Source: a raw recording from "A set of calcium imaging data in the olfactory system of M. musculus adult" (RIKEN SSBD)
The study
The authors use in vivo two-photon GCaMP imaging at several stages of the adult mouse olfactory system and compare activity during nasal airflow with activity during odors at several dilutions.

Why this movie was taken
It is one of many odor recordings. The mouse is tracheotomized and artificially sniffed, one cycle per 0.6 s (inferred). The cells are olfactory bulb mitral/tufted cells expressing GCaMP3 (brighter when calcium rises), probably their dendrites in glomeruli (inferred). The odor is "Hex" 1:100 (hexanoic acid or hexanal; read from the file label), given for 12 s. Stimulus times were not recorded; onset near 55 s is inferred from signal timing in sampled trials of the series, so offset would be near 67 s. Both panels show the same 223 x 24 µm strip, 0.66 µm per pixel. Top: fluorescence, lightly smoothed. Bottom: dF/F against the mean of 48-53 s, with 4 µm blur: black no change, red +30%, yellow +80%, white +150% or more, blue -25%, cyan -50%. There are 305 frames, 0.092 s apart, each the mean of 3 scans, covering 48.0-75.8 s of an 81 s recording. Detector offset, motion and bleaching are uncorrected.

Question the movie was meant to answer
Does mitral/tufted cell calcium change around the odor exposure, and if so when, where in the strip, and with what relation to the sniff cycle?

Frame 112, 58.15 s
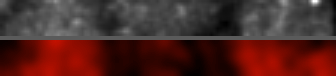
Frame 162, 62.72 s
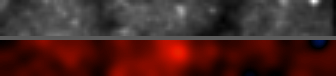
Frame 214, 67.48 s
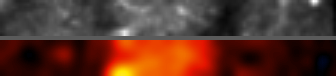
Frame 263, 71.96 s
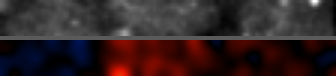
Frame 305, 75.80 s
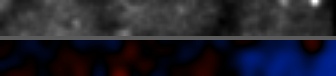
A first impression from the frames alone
Delayed surge in the middle glomerulus about 12 s after odor onset, when odor should be ending. Frames: the middle dendrites, near baseline during airflow and only about 5-6% up early in odor, jump from about 31% to 47% within 0.2 s near 67.4 s, then hold 50-60% until about 68.9 s. The earlier notes record a surge 11.9-12.2 s after onset in all four trials, so chance drift is unlikely. Established: offset responses occur in some glomeruli of the lateral bulb [PMC6768483]. Inference: this could be an off response, relief from inhibition as concentration falls, or a receptor pool that emerges from depolarization block or antagonism. It is the strongest event in this territory and is nearly absent at onset, so a mean taken early in odor would misclassify the glomerulus.

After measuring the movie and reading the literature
Odor-silent glomerulus surges as the odor should end
In four of four repeats, one glomerulus of the mouse olfactory bulb barely changes when an odor starts, brightens slowly during the odor, and then roughly doubles its signal about 12 seconds after onset, which is when the odor should stop.

A glomerulus is where one receptor type's sensory axons meet the dendrites of mitral and tufted cells. This strip contains three such territories. In clean air the left and right ones pulse with each artificial sniff; the middle one hardly does. At odor onset the left jumps and then adapts, and the right rises and keeps pulsing. The middle rises only about 6%, less than the dim gap beside it, so even that may be background light.

The surge is real. In the main movie the middle averages 27% before and 51% after the step at 67.39 s, the largest in the recording. All four trials show it, 12.0-12.3 s after onset, at 51-59%. It exceeds what the preceding ramp predicts (24-33%). The same detector sees the known left onset in 4 of 4 and finds no comparable step in other regions near the surge. Three-scan averaging, blurring and baseline division cannot make it, and the gray panel shows it too. The excerpt leaves the first 48 s unseen.

It is not an isolated event. The middle climbs from 59.4-61.6 s in all four trials and stands at 19-27% when the surge begins.

What is not shown is that odor offset causes it. Valve times are missing, duration never varied and there is no blank. I looked for an independent mark of offset in the neighbors and mostly failed: the left drops beyond its odor-period range in 1 of 4 trials, the right in 2 of 4, and in main neither falls. The link rests on the stated 12 s exposure. I still judge an odor OFF response most likely, about 80%.

The cause is open. The left is nearly back to baseline before the surge, and its slow fluctuations go with the middle's, not against them (0.43-0.76); release from that neighbor's inhibition is therefore not supported, though unseen neighbors could act. Recovery of an input silenced by strong odor fits as well and is equally untested. A pressure response at shut-off, as some glomeruli show in clean air (PMC6768483), is less likely because the middle scarcely follows airflow.

The nearest paper I opened, PMC13066794, reports anticorrelated ON and OFF patterns in the same dendrites in awake mice. Offset locking was shown for juxtaglomerular cells (PMC3578271), and slow rises and OFF responses for mitral cells (PMC4219419). What is left is one glomerulus with a ramp-then-surge to one odor over 12 s: a robust new case of a known kind. The source paper was not readable and may plot it.

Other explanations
1. Valve, pressure or airflow response at odor shut-off (about 8%). For: PMC6768483 shows some glomeruli respond in clean air when vacuum returns. Against: little sniff modulation of the middle in clean air (amplitude 0.006-0.012 against 0.068-0.079 in the right, 4 of 4), no sharp valve-on event, ramp beforehand. No blank.
2. Delayed response locked to onset, not offset (about 6%). For: ramp; neighbors give no consistent offset mark. Against: abrupt step at the stated duration, 4 of 4. Duration never varied.
3. Late contaminant or line residue at switch-off (about 5%). For: ramp plus surge. Untestable here.
4. Artefact (about 1%). Motion, saturation, spread from neighbors, display scale: checks speak against each. Spread: in the surge the middle's sniff ripple is 106-129 degrees from the right's (4 of 4).
Within the OFF explanation, the two causes (silenced-input recovery; release from inhibition) are not separated.

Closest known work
Nearest: PMC13066794 (opened, passages). Awake mice, GCaMP6f in mitral/tufted dendrites of glomeruli, 5 s odors; ON and OFF patterns anticorrelated, OFF activity lasting seconds, rebound excitation mentioned. Same: cell type, compartment, glomeruli favored after odor. Differs: awake, other odors, shorter exposure; ramp during odor followed by a surge not described in the passages read.
PMC3578271 (opened, passages): juxtaglomerular OFF responses shown offset-locked by varying duration; differs in cell type and 2 s pulses.
PMC4219419 (opened, passage): slow rises in some cells and occasional mitral OFF responses to long odors; single cells.
PMC6768483 (opened, passages): post-odor glomeruli in lateral bulb, mostly at low concentration, part of which vacuum onset in clean air reproduces; weaker support for a chemical OFF response than the first reader implied.
PMC6397952 (opened, passages): mitral/tufted spikes selective for concentration decrements.
PMC8059884 (opened, passages): slow facilitating glutamate input, including to hexanoic acid; suppression mostly inherited from input.
Left as new: one glomerulus, one odor, with a ramp-then-surge over 12 s.

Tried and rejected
- Neighbors as an offset clock: rejected. Left outside its range in 1 of 4, right falls beyond range in 2 of 4. My first draft said the left loses its response at this time; that is withdrawn. The difference map of main shows left pale blue, but the four-window means do not fall.
- Ramp as release from the left: detrended correlation is positive, 0.72, 0.43, 0.76, 0.44; with the right 0.04, 0.15, -0.04, 0.50. Not supported.
- Surge inhibiting its neighbors: only other3 shows both low (-5%, 1%); not claimed.
- Early activation or suppression of the middle: neither shown.
- Chance: largest step at 67.20-67.39 s in 4 of 4.
- Motion: landmark shift across the surge near zero in 2 of 4, about 0.2 source pixel in main and other4.
- Data handling: each frame averages 3 scans and the panel is blurred over 4 um; these can smear time by about 0.1 s and edges by a few um, but cannot create a seconds-long event in one territory. Baseline division with no offset subtraction affects percentages, not timing; the gray panel shows the same rise. The excerpt (48.0-75.8 of 81 s) omits the first 48 s, so earlier surges without odor cannot be excluded; none occurs in the 7 s before odor in 4 of 4.

